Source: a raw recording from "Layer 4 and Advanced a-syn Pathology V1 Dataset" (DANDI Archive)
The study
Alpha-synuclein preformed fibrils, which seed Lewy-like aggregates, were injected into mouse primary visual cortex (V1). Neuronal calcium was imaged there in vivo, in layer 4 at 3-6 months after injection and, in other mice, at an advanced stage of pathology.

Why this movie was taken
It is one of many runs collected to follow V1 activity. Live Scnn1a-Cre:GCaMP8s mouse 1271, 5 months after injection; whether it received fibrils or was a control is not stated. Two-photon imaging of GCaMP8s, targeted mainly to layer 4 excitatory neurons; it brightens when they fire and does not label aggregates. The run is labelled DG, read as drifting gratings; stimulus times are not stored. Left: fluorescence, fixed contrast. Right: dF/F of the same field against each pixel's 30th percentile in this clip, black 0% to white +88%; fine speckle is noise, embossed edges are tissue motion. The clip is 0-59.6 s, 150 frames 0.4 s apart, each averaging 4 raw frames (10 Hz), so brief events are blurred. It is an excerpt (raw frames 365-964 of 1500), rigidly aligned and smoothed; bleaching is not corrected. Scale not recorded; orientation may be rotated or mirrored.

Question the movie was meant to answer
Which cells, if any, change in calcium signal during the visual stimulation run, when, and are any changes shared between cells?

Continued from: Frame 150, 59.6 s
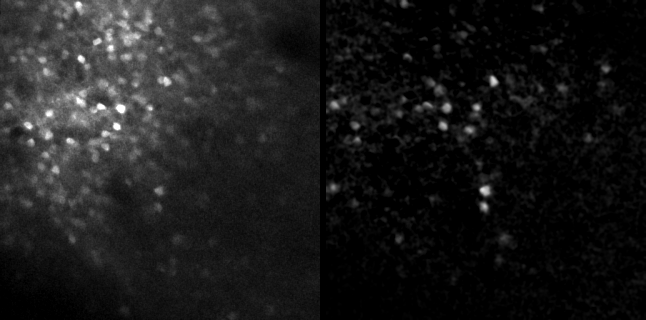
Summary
Excitatory V1 neurons, probably mostly in layer 4, fire in changing sparse sets. Spiking admits calcium, GCaMP8s brightens, and the signal fades as calcium is cleared. A few cells are active at 0.0 s. A crowded-region group then fires together at 2.0-4.8 s and gives way to a partly new set from 5.6 s, before near-silence around 9-10 s. Turnover continues, with some cells firing again at intervals near 4 s (one at 14.8, 18.4 and 26.0 s). The densest clusters of onsets come at 36.8-37.2 and 40.8-41.2 s, and another at 55.6-56.0 s. One central cell dominates at 30.0-30.8 s, another crowded-region cell at 41.2-43.6 s, and activity is low by 46.0 s. A final group persists to 59.6 s.

A diffuse signal, probably from axons and dendrites, rises and collapses about every 4 s (for example, high at 2.4, 7.2, 10.8, 18.8, 27.2, 42.8, 46.8 and 55.2 s), with a few weak or irregular cycles. It is shared by crowded and sparse parts. Motion or focus shifts probably distort some of these changes, but frame-to-frame image motion shows no 4 s beat.

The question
Largely. Many neurons clearly change their calcium signal, especially in the crowded region, with isolated responders on the sparse side. Most widely shared is the diffuse signal, which peaks with a 4.0 s period. About 30% of somata carry the same period after neuropil is subtracted, against 1-6% at most nearby frequencies. Some peak with the diffuse rise and others about 1.5-2 s later, as it falls. The pattern of active cells also resembles itself more at multiples of 4 s. The same period is clear in two other grating runs, one from this mouse, and absent from a spontaneous run in another mouse; one grating run with more motion did not show it. The beat is therefore probably the grating cycle, although stimulus times are not stored, so which grating drove which cell, and whether a cell answers onset or offset, cannot be read. Cells' durations usually differ, and many show no beat. The clip says nothing about alpha-synuclein, because treatment is unknown.

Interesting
1. The 4 s beat is steadier in the diffuse signal than in single cells. In layer 2/3 of mouse V1, neuropil responses to moving gratings are likewise more reliable than those of nearby somata [PMC5519560]. I am confident of the rhythm, fairly confident that it is visual, and unsure how much is neuropil rather than out-of-focus cells. Stimulus and locomotion records and a calcium-insensitive reference fluorophore would test this.

2. A crowded-region margin cell and a distant field-edge cell brighten together at 4.4, 12.0-12.4, 24.0-24.4 and 56.0-56.4 s, intervals close to 8, 12 and 32 s. The return of one grating to two similarly tuned cells would explain this; confidence is moderate. Tuning curves from the full run, compared with time-shuffled traces, would test it.

3. One cell near the field's edge stays bright from 5.6 to about 15 s, through several diffuse rises and falls. This suggests sustained spiking, or perhaps altered excitability or calcium clearance. I am fairly sure of the persistence, but unsure of its cause. Targeted recording during imaging, with aggregate labelling and known controls, could separate these.

